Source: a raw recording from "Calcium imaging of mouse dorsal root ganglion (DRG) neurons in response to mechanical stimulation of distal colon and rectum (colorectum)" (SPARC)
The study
The authors remove mouse colorectum with its spinal nerves and dorsal root ganglia (DRGs, T12 to S1), keep them alive at 32–34°C, and image whole ganglia during mechanical, then chemical, stimulation of the colorectum.

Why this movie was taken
It is one of many recordings made to find and locate ganglion neurons serving the colorectum, a small share of the total. This is an S1 DRG from a male, 22.8 weeks, zymosan group. The stimulus, read from the file name, is probably graded distension (15 to 60 mmHg); onset times are not recorded. VGLUT2 neurons express the calcium sensor GCaMP6f (brighter when calcium rises); widefield. Top: fluorescence, reduced in size. Bottom: the same field, aligned, showing each spot's rise over its baseline relative to its surroundings (black none, white 4%), lightly smoothed. It hides field-wide changes, and focus shifts, movement or debris can light it up; rings or crescents during shifts are probably dust on the optics. 175 frames, listed as 0 to 34.8 s, one in 12 of 2100 kept, so brief events can be missed; the record's frame rate does not fit this file. Scale unknown. Nobody chose it for its content; it may be uneventful.

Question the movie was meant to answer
Do any neurons in this ganglion change calcium during the recording, and if so, where and when?

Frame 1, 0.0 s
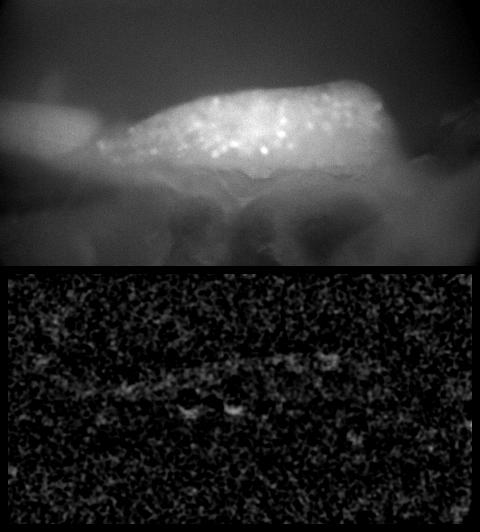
This S1 dorsal root ganglion holds the cell bodies of sensory neurons, each with an axon that splits into one branch toward the periphery and one toward the spinal cord. Only a small share serve the colorectum. When the gut wall stretches, mechanosensitive endings there depolarize and fire; as spikes reach the soma, voltage-gated calcium channels open, and GCaMP6f in the VGLUT2 neurons should brighten quickly, then fade over one to two seconds as calcium is cleared (PMC6513768). The stimulus, probably stepped distension, tests which somata are driven and at what pressure; the zymosan group matters because intracolonic zymosan makes mice hypersensitive to colorectal distension (PMC3477568).

At the start the ganglion looks quiet. Scattered round somata stand out from a diffuse glow, most likely out-of-focus neurons and tissue autofluorescence, but a bright soma may simply express more sensor or hold more resting calcium, so brightness alone does not show firing. The strongest relative signals are thin crescents under two of the brightest cell groups along the lower margin, with a faint band along the upper edge. Calcium entry should fill a whole soma, so the crescents are probably dust shadows rather than cells. No neuron is convincingly active yet.

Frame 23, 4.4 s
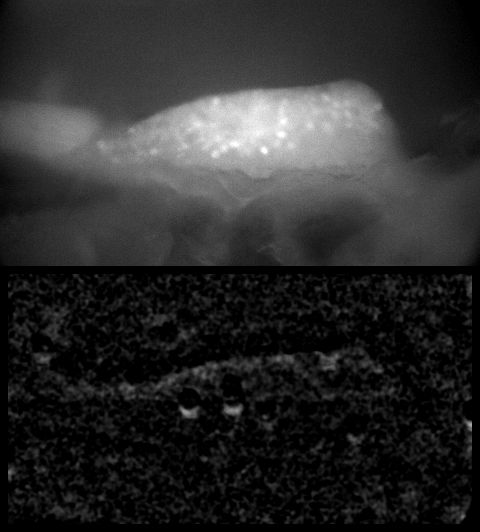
No neuron in the ganglion shows a convincing calcium rise over these 4.4 s. Firing should brighten a whole soma, on its own schedule, but no signal here fills a cell body, and the bright somata keep their pattern and relative brightness. Instead, matching crescents, each beneath a dark disc, are clearer by 0.8 s and then hold nearly steady. They all face the same way and also lie outside the ganglion, where there are no sensory somata, so they are probably dust.

The ganglion itself stays where it was, without measurable movement, so this is the preparation at rest. The steady crescents and the weak, sustained band along its upper margin therefore do not report anything happening to the tissue now; they probably mean only that this resting position differs from the one used as the display's baseline. The quiet fits a stimulus not yet begun or few colorectal afferents in view; weak or brief firing could still go undetected.

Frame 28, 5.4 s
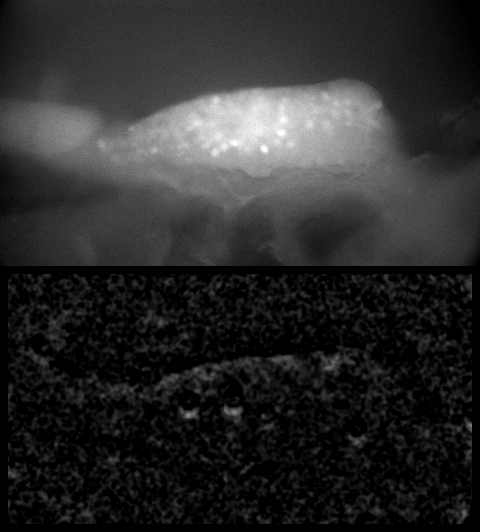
The ganglion's neurons stay quiet through this second: no soma brightens as a whole, and the bright cells keep their relative brightness. What changes is the tissue's position. After about five seconds at rest, the ganglion begins to slide toward its upper margin near 5.2 s, its somata moving together by roughly a sixth of a cell width at 5.4 s, while the dust crescents weaken, both over the ganglion and outside it. The faint band along the upper margin also fades a little, mostly toward the tapered end and the neighbouring nerve or tissue.

Separate neurons ending a burst would dim cell by cell, so this shared fading fits tissue moving under fixed dust. The preparation is leaving its resting position, so something has started to push or pull on it; colorectal distension, tension through the attached nerve or a change in bath flow could be responsible. Movement alone does not show that the colorectum was distended, and a calcium rise weaker than the remaining flicker could still be missed.

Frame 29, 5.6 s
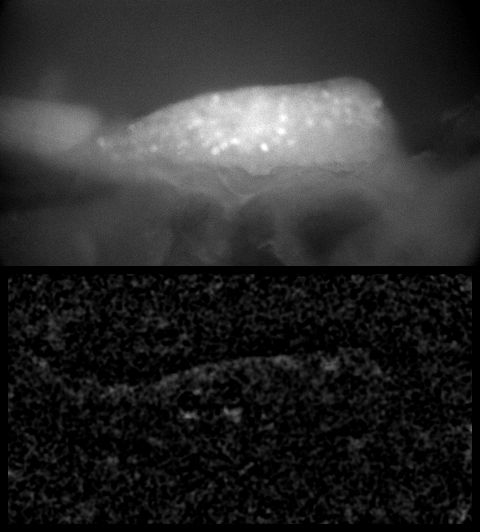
The ganglion's neurons remain quiet while the whole preparation keeps moving. In about 0.2 s the somata slide together toward the upper margin, by roughly a quarter of a cell width, and the connective tissue beneath them travels along by a similar amount. Spikes would leave cells in place and brighten them individually; instead the bright somata keep their spacing and relative brightness. Neither heartbeat nor breathing can drive this in an excised preparation, so distension of the attached colorectum, tension through the tissue or bath flow is more likely.

The dust crescents weaken again and the dark discs above them shrink, as expected while the tissue is carried farther from its resting position beneath fixed dust. The upper-margin band persists, reaching faintly toward the tapered end. One small patch near the blunt end also persists without growing, and does not clearly fill a soma, so it is not evidence of firing.

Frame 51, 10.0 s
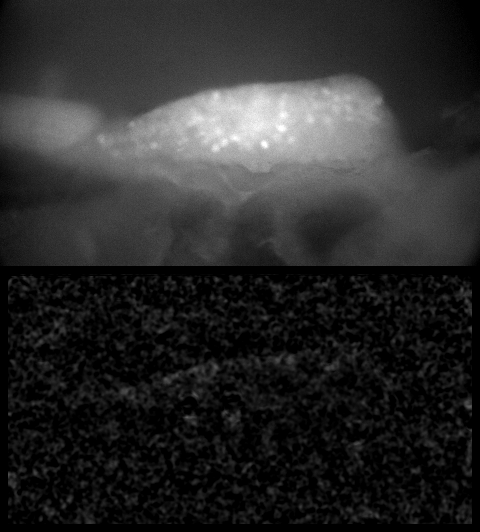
The ganglion's neurons stay quiet while the preparation is carried away, held and released. The somata travel together toward the upper margin until they lie slightly more than one cell width from rest, most of it by 6.4 s. They hold there for over three seconds, easing back a little from about 8.8 s, then start a faster return at 10.0 s. By 6.4 s the dust crescents have flipped from below their dark discs to above them, both over the ganglion and outside it; by 10.0 s they have almost gone.

This displacement, hold and release last about 4.8 s in all, close to the 5 s distension steps used elsewhere in a similar preparation (PMC6513768). Stretch of the colorectum pulling on the attached tissue could therefore produce it, though a gut contraction or bath flow is not excluded. The somata keep their relative brightness and no signal fills one. The small patch near the blunt end fades without growing, which further weakens any case for firing. Weak calcium rises could still be hidden.

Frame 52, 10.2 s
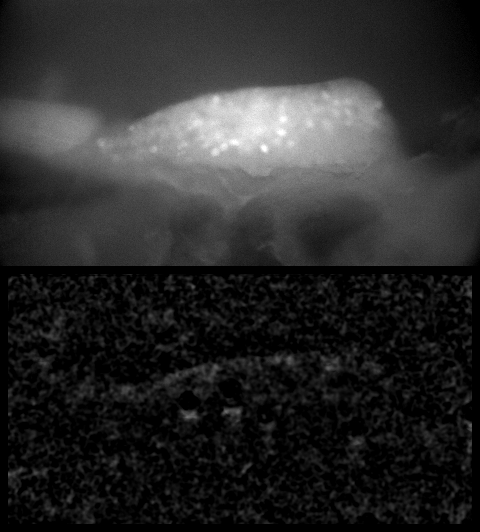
The ganglion is being released back toward rest, with no sign that its neurons are firing. In about 0.2 s the somata slide together away from the upper margin by roughly half a cell width, keeping their spacing, and the connective tissue just beneath travels with them. They now lie only about a quarter of a cell width from where they started. The dust crescents return below their dark discs, as they were during the first seconds. Several somata look crisper, but many sharpen at once, as expected when motion blur or defocus eases, and no calcium signal fills a cell body.

The return is much faster than the outward slide, which took about a second. A load applied gradually and then let go suddenly would do this, as when a distending pressure is switched off; a slow contraction of the gut should relax more gradually. One such event cannot settle the cause.

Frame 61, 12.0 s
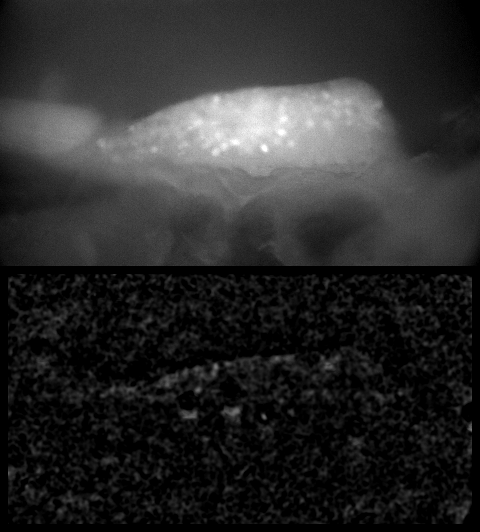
The ganglion still gives no convincing sign of firing, although its brightest soma deserves watching. From about 10.4 to 11.6 s the preparation creeps the last fraction of a cell width back to its resting position, and the dust crescents strengthen with it. Then it starts to leave again, moving about a fifth of a cell width toward the upper margin by 12.0 s, and the crescents weaken. The patch near the blunt end strengthens and fades with them, so it too probably reflects movement.

At 12.0 s a small, compact signal sits on the brightest soma near the lower margin, with weaker ones on a few other somata that were already bright. Calcium entry could do this, but several cells gaining faintly together, just as the tissue moves, better fits a change in focus or cells sliding under dust: the brightest soma lies in one of the dust shadows. Its signal also flickered faintly earlier in this interval. A rise that outlasts the movement and then decays smoothly in that cell alone would favour firing.

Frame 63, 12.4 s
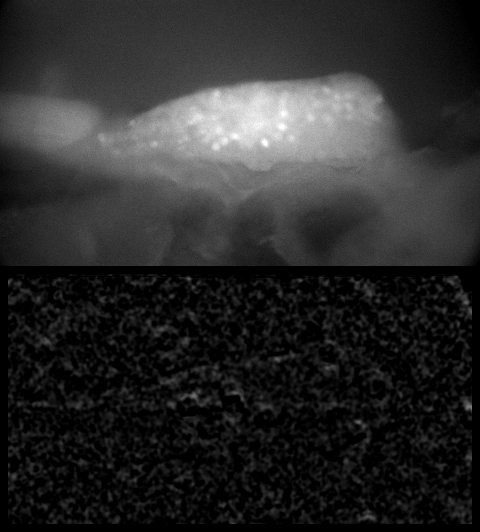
The ganglion is carried toward its upper margin a second time, and the suspected response in its brightest soma disappears along the way. That soma's compact signal is weaker by 12.2 s and gone by 12.4 s, together with the faint signals on neighbouring somata. It therefore fails the test I set, of a rise outlasting the movement in one cell alone, and a brief change in focus or alignment is the better reading. GCaMP6f can fade quickly after a few spikes, so a tiny transient is not excluded.

The somata move most of a cell width in 0.4 s, keeping their spacing, and the connective tissue travels with them. The dust crescents weaken, then flip above their dark discs, as they did in the first displacement. This departure comes six to seven seconds after the first, following a rest of about two seconds. Repeated distension steps could drive it, as could slow contractions of the attached gut or cyclic bath flow; two displacements only hint at a rhythm.

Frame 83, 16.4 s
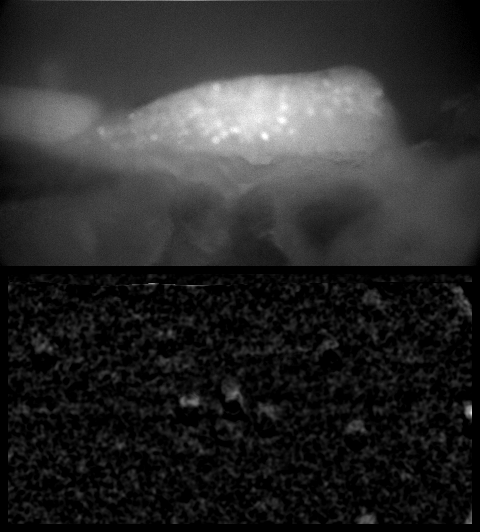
No neuron shows a separable calcium rise; the ganglion completes its second displacement and is again held at the far end. Its somata travel nearly one more cell width toward the upper margin, mostly by about 14.4 s, then stay nearly still, with spacing and relative brightness preserved. They now lie about 1.7 cell widths from rest, against about 1.1 the first time. A larger second displacement, held for a similar time, fits a stronger load better than a cycle of fixed size, as a step up in distending pressure would be; gut contractions and bath flow are not excluded.

One diffuse patch lies close to the brightest soma, but it had a dark partner beneath it and rose and faded with crescents outside the ganglion, so dust is likelier than firing. By 16.4 s those crescents weaken although the somata have hardly moved back; the relative view is smoothed over time, so this probably anticipates a movement about to begin. Dust shadows could still mask a weak response here.

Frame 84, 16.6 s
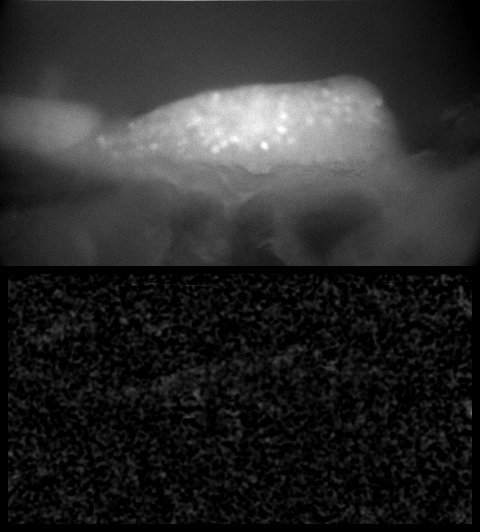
The ganglion snaps back from its second hold, and no neuron shows a calcium rise. In 0.2 s its somata move together away from the upper margin by slightly more than one cell width, keeping their spacing. They are still a little over half a cell width short of rest. Several sharpen at once, including the neighbours of the brightest soma, as expected from refocusing. The relative signals fade almost to noise inside and outside the ganglion. The patch near the brightest soma goes with them, which strengthens the dust reading over firing.

This return comes about 6.4 s after the first, and both are abrupt, so the load is being removed on a regular schedule. The larger displacement before this release suggests that the load itself grew. The attached nerve and the deeper tissue move by nearly the same distance as the ganglion, so the whole preparation is carried rather than the ganglion alone being tugged. Stepped distension of the attached colorectum could do this, though rhythmic gut contraction or bath flow remains possible.

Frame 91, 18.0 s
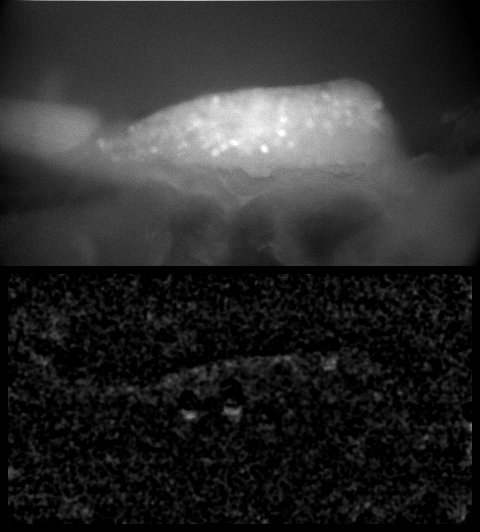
The ganglion completes its return to the side it occupied at the start and pauses there, again with no convincing calcium rise in any neuron. Its somata move about another half cell width away from the upper margin, keeping their spacing and relative brightness. The dust crescents reappear beneath their dark discs by 16.8 s and strengthen until about 17.6 to 17.8 s. This repeats the hold seen one cycle earlier, so the preparation is probably driven by something regular.

The patch near the blunt end returns with the crescents and stays roughly level, neither filling a soma nor decaying as a burst of spikes would. This is its third appearance at this position, which makes a movement or dust signal much likelier than firing, though a neuron excited by the same cycle could in principle keep the same timing. A fainter patch beneath the blunt end, at the connective-tissue border, comes and goes and is not a cell response.

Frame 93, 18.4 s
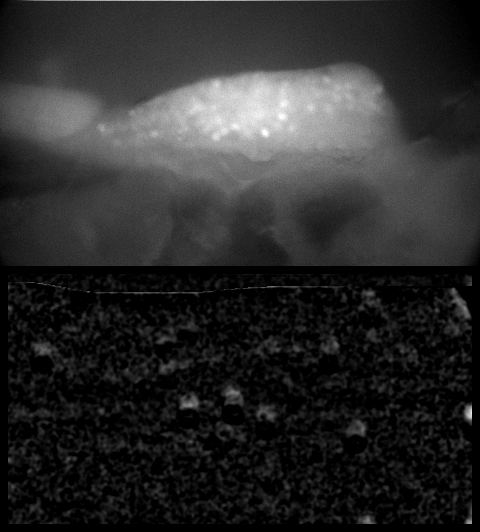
The ganglion starts a third displacement, and no neuron shows a calcium rise of its own. Its somata move together toward the upper margin by about half a cell width in the first 0.2 s, then roughly one and a half more in the next 0.2 s, keeping their spacing and relative brightness. The connective tissue and deeper tissue travel by a similar amount, and somata at the blunt end soften, probably from defocus or motion blur.

This departure comes a little over 6 s after the last, so the timing is regular, but the strength is not: within 0.4 s the somata are already farther from rest than at the end of the second hold, and they got there much faster. A load that grows from step to step, such as rising colorectal pressure, fits this better than steady bath flow, though stronger gut contractions are not excluded. The relative signals nearly vanish at 18.2 s, then reappear flipped above dark discs, including outside the ganglion. The blunt-end patch flips with them, shifting by about two cell widths although the view is aligned to the tissue. A firing soma would stay put, so this patch is almost certainly dust.

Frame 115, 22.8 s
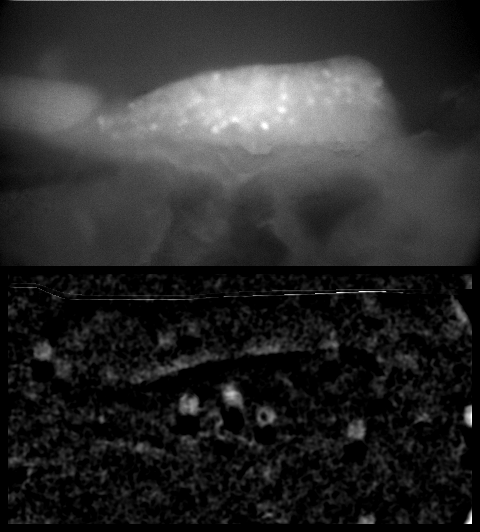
One neuron at the ganglion's tapered end gives the best calcium response so far. A compact signal, absent at 21.4 s, starts to build by 21.6 s, peaks near 22.0 s about 5% above the cell's starting level, and is only a trace at 22.8 s. It lines up with a dim soma that was already visible beside a brighter one. Its cell-sized extent, rise over about half a second and fading within a second fit a brief burst of spikes opening calcium channels, with GCaMP6f dimming as calcium is cleared. It has no dark partner, its neighbours do not brighten with it, and it stays in place within the tissue, which makes a drifting particle unlikely.

The ganglion's somata had moved nearly another cell width toward the upper margin, mostly by 20.6 s, and were nearly still when this signal appeared, so movement explains it poorly. The event comes almost four seconds into the third hold. In other recordings of this ganglion the same cell brightens repeatedly, also before the tissue first moves, so spontaneous firing is likelier than a response to distension. Nothing shows that it serves the colorectum. The sustained upper-margin band and dust signals follow the hold.

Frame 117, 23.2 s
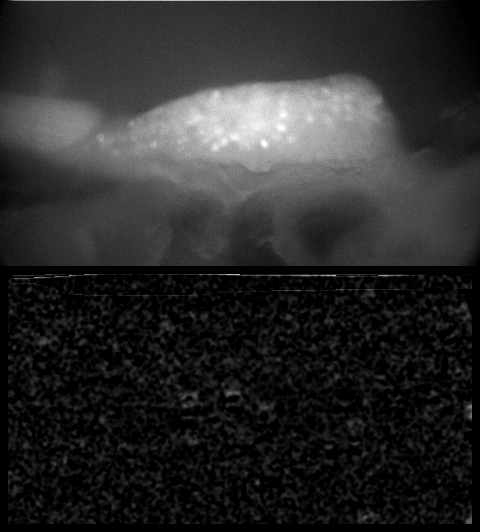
The ganglion snaps back from its third hold, and no neuron adds a calcium rise. Its somata move together away from the upper margin, about half a cell width by 23.0 s and nearly two more by 23.2 s, keeping their spacing and relative brightness while the connective and deeper tissue travel with them. The upper-margin band and the dust signals weaken, then nearly vanish, although the tissue is still most of a cell width from rest.

This abrupt return comes about 6.6 s after the last, close to the earlier 6.4 s. The releases are regular in time, but the displacement they undo has grown each time, from about one to almost three cell widths. A stepped load such as rising colorectal pressure fits this better than constant bath flow; rhythmic gut contraction remains possible.

The neuron at the tapered end no longer stands out from the flicker. Most of its signal had faded before this return began, which fits calcium clearance better than movement, but it does not link the cell to the colorectum.

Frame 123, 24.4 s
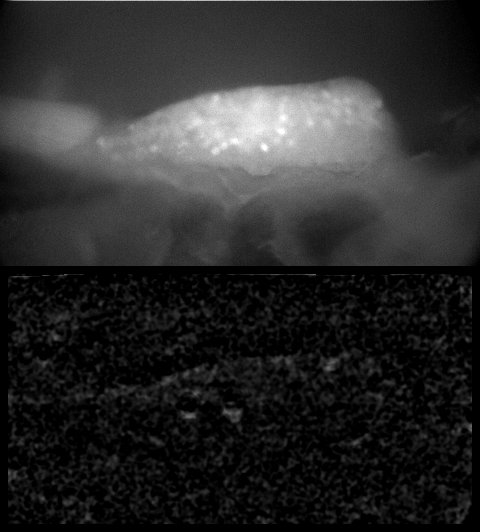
The ganglion creeps back after its third release, and no neuron shows a calcium rise of its own. Its somata slide about another half cell width away from the upper margin, slowing steadily until 24.4 s, with spacing and relative brightness preserved. They are still more than a third of a cell width short of where they began, so recovery after this larger displacement is less complete than after the earlier ones; tissue that has been stretched probably needs longer to recoil. The dust crescents flip back below their dark discs and strengthen to about 24.2 s, then ease slightly.

The blunt-end patch returns for a fourth time, again with the crescents, as expected of dust. The upper-margin band also returns, spreading faintly over the neighbouring somata. It has now appeared at both ends of the movement, so a focus or alignment change is likelier than many neurons firing together.

The neuron at the tapered end stays quiet here. Its earlier signal came while the ganglion was held at the far end, so this quiet near rest does not tell whether the load drives it.

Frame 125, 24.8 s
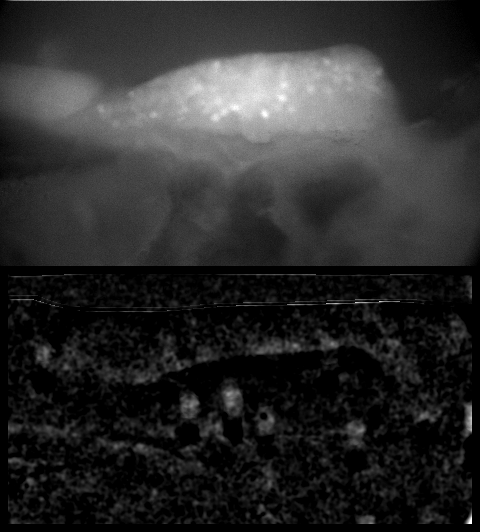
The ganglion starts its fourth displacement, faster and farther than before, and no neuron shows a calcium rise of its own. Its somata move less than half a cell width toward the upper margin by 24.6 s, then roughly four more by 24.8 s, keeping their spacing. The connective and deeper tissue travel nearly the same distance, so the whole preparation is displaced. The departure comes a little over 6 s after the last. Its greater size continues a trend, since every displacement so far has been larger than the one before, as expected if the colorectum is distended in rising steps; a stronger gut contraction is an alternative.

The relative signals almost vanish at 24.6 s, then return as bright patches above dark partners, including outside the ganglion, as dust would. A ring lies round the brightest soma, as expected when that cell slides out from under a dust shadow. The dark strip just inside the upper margin, probably from the displacement, could hide weak responses there. The neuron at the tapered end shows no clear second event.

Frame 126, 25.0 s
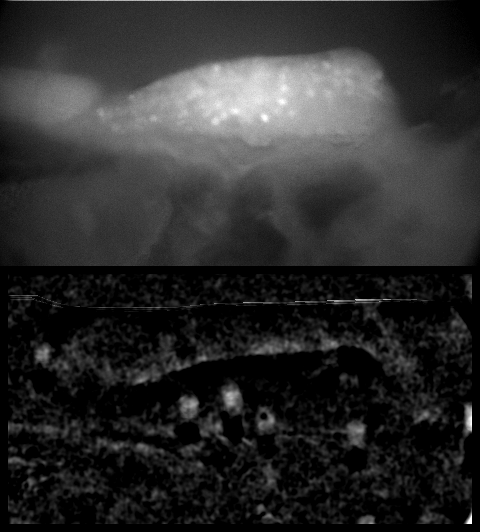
The ganglion partly rebounds from its large fourth displacement, and no neuron shows a convincing calcium rise. Within 0.2 s its somata slide together nearly half a cell width away from the upper margin, keeping their spacing, and several sharpen at once as motion blur or defocus eases. In earlier displacements the tissue held for seconds at this end, so this quick reversal looks more like elastic recoil after an overshoot than the usual return. The connective and deeper tissue move back by the same distance as the ganglion, so whatever recoils is larger than the ganglion's own attachments, probably the whole preparation or the distended gut it hangs from.

The ring round the brightest soma still has a dark center, and the bright patches keep their dark partners, so displaced dust remains the better reading. The neuron at the tapered end shows no clear event, giving no sign that this stronger pull excites it, though responses inside the dark upper strip could be hidden.

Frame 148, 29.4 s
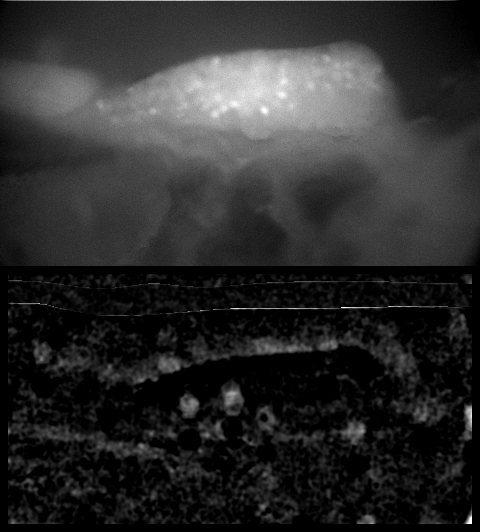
The ganglion is held at the far end of its fourth displacement, and only the neuron at the tapered end hints at activity. Between about 26.2 and 26.8 s that cell gains roughly 2%, less than half its earlier event and only just above the flicker, so it is a possible second brief burst, not a clear one. It begins well over a second after the pull, so it is not an onset response.

After the rebound the somata creep toward the upper margin by almost one more cell width, roughly half of it by 25.8 s and the rest more slowly, with spacing and relative brightness preserved, ending about five cell widths from the starting position. The connective and deeper tissue creep by the same amount. Fast displacement, brief recoil and slow creep are what a soft, viscoelastic tissue does under a sustained load; a gut wall yielding at constant pressure would behave this way, but pressure is not recorded here. As the ganglion creeps, the dark partners slip farther from their bright patches, as expected of dust fixed to the optics. A patch growing at the upper margin near the tapered end straddles the tissue edge instead of filling a soma, so movement is likelier than firing. The dark upper strip could still hide weak responses.

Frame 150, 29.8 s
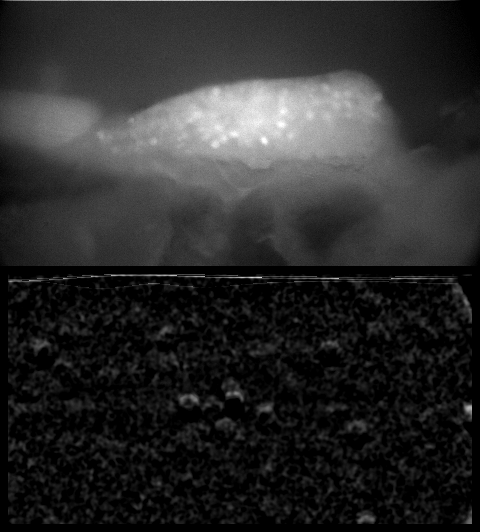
The ganglion snaps back from its large fourth displacement, and no neuron shows a calcium rise of its own. Its somata move together away from the upper margin by a little over three cell widths by 29.6 s, then about half a width more by 29.8 s, keeping their spacing and relative brightness. The connective and deeper tissue travel nearly as far, so the whole preparation is carried back. This return comes about 6.4 s after the last, and again nearly 5 s after the departure, so the load kept its timing while its strength grew, which fits rising distension steps.

The dark strip, the upper-margin band and the patch at its tapered end all fade with the movement, which strengthens the view that displacement caused them. The strip's clearing uncovers no soma still elevated, though a response could have ended beneath it. The ring round the brightest soma also disappears, while the remaining crescents above dark discs fit tissue still more than one cell width from rest. The neuron at the tapered end shows no event.

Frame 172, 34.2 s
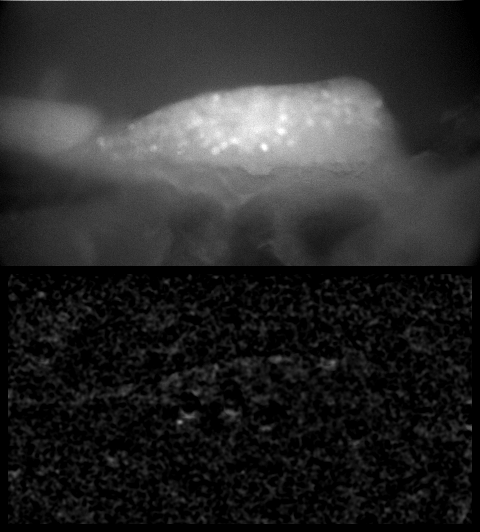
One neuron near the ganglion's lower margin, about ten cell widths toward the tapered end from the brightest soma, gives the clearest calcium response in the movie. A compact signal is faint at 32.8 s, builds to a peak of about 8% at 33.4 s, falls to half by 33.8 s and to about a quarter by 34.2 s. It lines up with a small soma that was already visible beside a dust crescent, but that crescent and its neighbour hardly change. The signal stays on that soma throughout, and the ganglion is almost still by then, so a brief burst of spikes with fast calcium clearance explains it better than movement or a drifting particle. The cell's target is unknown.

The somata settle almost one more cell width from the upper margin, mostly by 31.2 s, and the crescents flip below their dark discs. The ganglion then stays there, although a further displacement was due near 31 s. Four growing displacements and then none would match a protocol of four pressures, 15 to 60 mmHg, with the gut now released. The neuron therefore fires almost four seconds after the last load is removed, which fits spontaneous or delayed firing better than a direct response to stretch.

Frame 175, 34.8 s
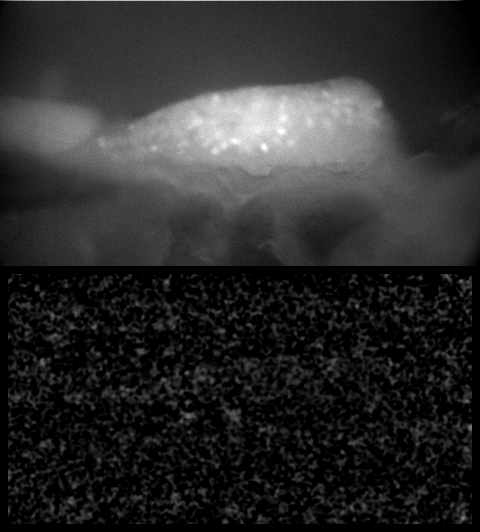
The neuron near the lower margin finishes its calcium decline as the movie ends. Its signal still stands out faintly at 34.2 s, then weakens at 34.4 s and is only a trace by 34.6 s, while the adjoining dust crescent changes much less. A smooth fade over about a second in one still cell fits calcium clearance after a brief burst of spikes and further weakens a movement explanation. The last frame is grainier everywhere, so the loss of the final trace and the weaker crescents there mean little.

The ganglion stays almost still, still a little short of its first position, and no fifth displacement begins, so the load has probably ended.

In answer to the question, two neurons brighten briefly, with peaks near 22.0 and 33.4 s, the first perhaps again, weakly, near 26.6 s, with no group response. The tapered-end cell is also active in other recordings of this ganglion, before any movement, so its firing is probably spontaneous. Neither can be tied to distension or to the colorectum, and weak or very brief firing could have been missed.

